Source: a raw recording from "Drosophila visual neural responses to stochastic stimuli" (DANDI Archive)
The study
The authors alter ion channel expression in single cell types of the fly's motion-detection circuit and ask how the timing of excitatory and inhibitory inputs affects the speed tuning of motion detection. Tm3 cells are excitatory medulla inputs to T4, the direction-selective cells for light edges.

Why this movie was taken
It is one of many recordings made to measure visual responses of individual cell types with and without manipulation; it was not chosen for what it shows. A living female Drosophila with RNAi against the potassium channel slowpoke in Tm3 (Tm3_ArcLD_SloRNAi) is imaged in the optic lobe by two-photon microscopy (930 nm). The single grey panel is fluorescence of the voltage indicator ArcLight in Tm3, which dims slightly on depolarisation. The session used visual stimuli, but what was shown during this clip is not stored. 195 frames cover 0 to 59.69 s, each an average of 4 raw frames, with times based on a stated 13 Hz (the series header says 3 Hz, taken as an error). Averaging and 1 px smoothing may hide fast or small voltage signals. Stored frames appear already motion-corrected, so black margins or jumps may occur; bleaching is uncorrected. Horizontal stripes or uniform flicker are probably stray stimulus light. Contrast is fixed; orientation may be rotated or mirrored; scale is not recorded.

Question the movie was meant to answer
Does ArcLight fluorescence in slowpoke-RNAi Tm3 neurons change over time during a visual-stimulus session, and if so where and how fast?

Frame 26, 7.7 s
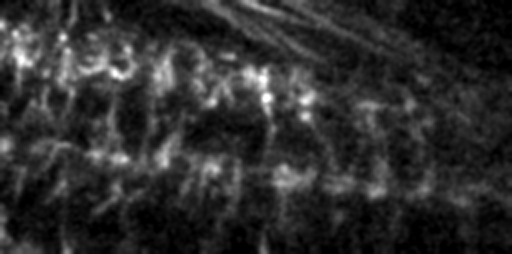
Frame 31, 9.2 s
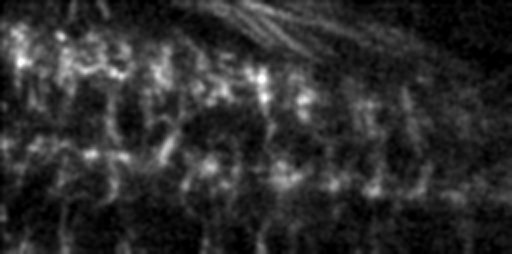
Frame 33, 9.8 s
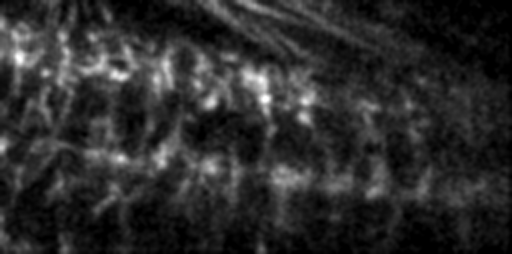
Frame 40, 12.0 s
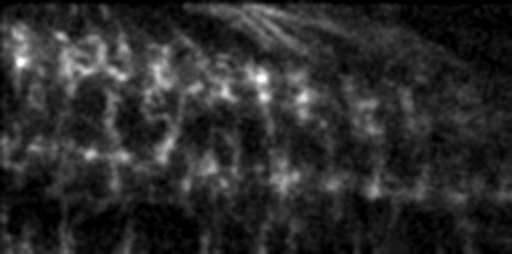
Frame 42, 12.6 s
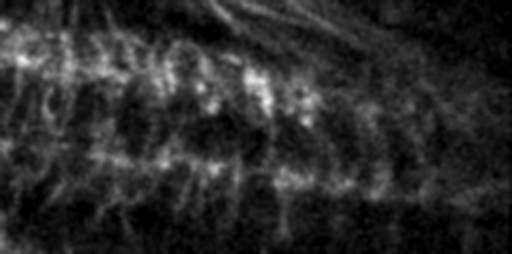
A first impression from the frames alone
Tm3 ArcLight ramps up and down every 10 s instead of stepping to a plateau. The notes report lows about 10 s apart and highs near 8.5, 18.5, 28.5, 38.5, 48.5 and 58.5 s. Both layers change together by about 4 to 10% over roughly 5 s each way. This is too small to judge by eye in the contact sheets. ArcLight's main response is known to take tens of milliseconds, so a ramp without a clear plateau implies a slow process in the cell or its inputs. If the irregular stray light marks a fluctuating stimulus, a sustained dimming would mean that Tm3 rectifies and slowly integrates contrast. Activity-linked acidification is an equally serious reading because ArcLight is pH-sensitive. Slowpoke loss is not shown to be the cause, since a similar rhythm was noted in a cacophony-RNAi fly.

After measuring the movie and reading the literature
Fly neurons' voltage glow dims slowly during flicker
In three flies with less slowpoke potassium channel in Tm3 visual neurons, the glow of a voltage sensor drifted down during every measured 5-second bout of what looks like flickering stimulus light and drifted back up in every pause, more slowly than the sensor's main response, but whether voltage, acidity, the sensor or the recording causes it is untested.

Tm3 cells carry light-increment signals to the fly's motion detectors. Here they express ArcLight, which dims on depolarisation. What cannot be tested comes first: no stimulus log, raw frames or pH-only sensor is available, and only one control is usable, so cause and genotype remain open.

The rhythm itself is real. In the main slowpoke-RNAi fly, labelled tissue brightens and dims with a 10.0 s period and about 8% swing, beyond 3000 correlated-noise surrogates. It sits in overall brightness, not shift or blur, and does not depend on dropping lurch frames. The first reader's location is too narrow: the fibre bundle changes as much as both layers.

Dark-background flicker switches on for five seconds and off for five with the same period. I infer that this is the display. Using windows set by that flicker alone, brightness falls in 17 of 17 complete flicker windows and rises in 16 of 16 pauses across three slowpoke-RNAi flies; one partial window at the main clip's start rose. The effect is weak in one of the three, where the whole-field confidence interval includes zero. In the main movie an instant step fits almost nothing, while a relaxation of about 4 s fits, with wide limits. Slopes ease off within each half, so it is not a strict ramp.

The single cacophony-RNAi fly shares the clock but brightens in a step, in 6 of 6 flicker-pause pairs. This goes against the reader's 'similar rhythm'. In other2 and other3 the mean is also higher in flicker than in the next pause in 4 of 6 pairs each, with best-fit lags of 1.0 and 1.25 s, so a small brightening may be mixed in there too, and the contrast with the cacophony fly is less clean. One control has a gate and no rhythm; a 4% ramp would have been seen there, a 2% one barely. The other control is uninformative.

A slow process is therefore supported; slow contrast integration by Tm3 is not shown. Activity-linked acidification is my leading cause, below even odds: fly terminals do acidify within seconds (PMC4282566), but they recover far more slowly than here. Slow depolarisation, slow sensor recovery (PMC4658195), display-linked gain and axial drift remain. Unequal change within one frame in two other flies weighs against gain, but not in the main movie.

The source paper could not be opened. The practical message is modest: slow baselines in such recordings should not be read as voltage without a voltage-insensitive pH-sensor control and the stimulus log.

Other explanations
1. Slow true depolarisation or slow contrast integration in Tm3, about 25%. For: dimming is the right sign. Against: no fast step at onset or end in the main movie; fibres change as much as arbors. Untested: raw frames.
2. Slow sensor kinetics after sustained depolarisation, about 15%. For: ArcLight's off response slows with longer depolarisation and its baseline slopes under repeated pulses (PMC4658195). Against: explains slow recovery better than slow onset; the same sensor steps within 0.2 s in the cacophony fly.
3. Detector or laser gain tied to the display, about 12%. For: uniform fractional change in the main movie, so not excluded there. Against: mean background equal in both halves; unequal change within one frame that survives regressing x, y and blur (other2 1.3 against 4.8%; cacophony fly 5.2 against 2.7%); opposite sign in that fly; no rhythm in the gated control. Unlabelled fluorescence diluting some regions could also make the change unequal.
4. Stimulus-locked axial movement, about 8%. Against: shift, blur and lurch shapes carry little of the rhythm. A smooth drift in a thick layer that looks like gain is not excluded, and could also make the cacophony step.
5. Noise or bleaching: excluded.
(Causes 1, 2 and acidification share the 80%.)

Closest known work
Nearest, PMC4282566 (passages opened): fly larval motor terminals acidify about 0.1 pH unit on stimulation, tau 1.25 s, recovering tau 11 s, and the calcium-pump inhibitor slows it. Same: fly neurons, activity, seconds. Differs: pH dye, larval motor terminals, electrical stimulation, asymmetric time course. Left as new: only a stimulus-gated slow ArcLight relaxation in Tm3 in three slowpoke-RNAi flies.
PMC4658195 (passages opened): ArcLight off kinetics slow after prolonged depolarisation. Differs: oocytes and cultured cells.
PMC4242678 (only abstract and header returned): pH sensitivity of super ecliptic pHluorin.
PMC4878010 (passages opened): a related pHluorin sensor whose baseline follows intracellular pH. Differs: cultured cells, alkaline shift by its own proton channel.
PMC4994068 (passages opened): sustained ArcLight odour responses in fly olfactory neurons, matched by spikes; favours rival 1.
PMC6684792 (passages opened): ArcLight faster than GCaMP in mouse olfactory bulb, almost back to baseline between inhalations.
All 10 searches were used; none returned slow ArcLight dimming in Tm3.

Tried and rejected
Additive stray light: background subtraction leaves the rhythm. Bleaching. Autocorrelated noise. Shift, blur and lurch shapes. Instant step in the main movie. Excluding lurch frames as the source. Display clipping of bright pixels.
PROCESSING: averaging 4 raw frames and 1 px smoothing can hide a fast step below about 0.3 s but cannot by themselves turn a plateau into a 5 s relaxation. A beat between a periodic fast signal and the 3.25 Hz averaged sampling could give a false 10 s rhythm; it would not explain why the background flicker gate shares that period, but raw frames were not checked. The excerpt holds only six cycles. Fixed-contrast clipping cuts the darkest values, so background flicker size is approximate. Times rest on 13 Hz; at the header's 3 Hz the cycle would be about 43 s.
NOT SETTLED: separate dimming and recovery constants in other2 and other3; any role of slowpoke loss.

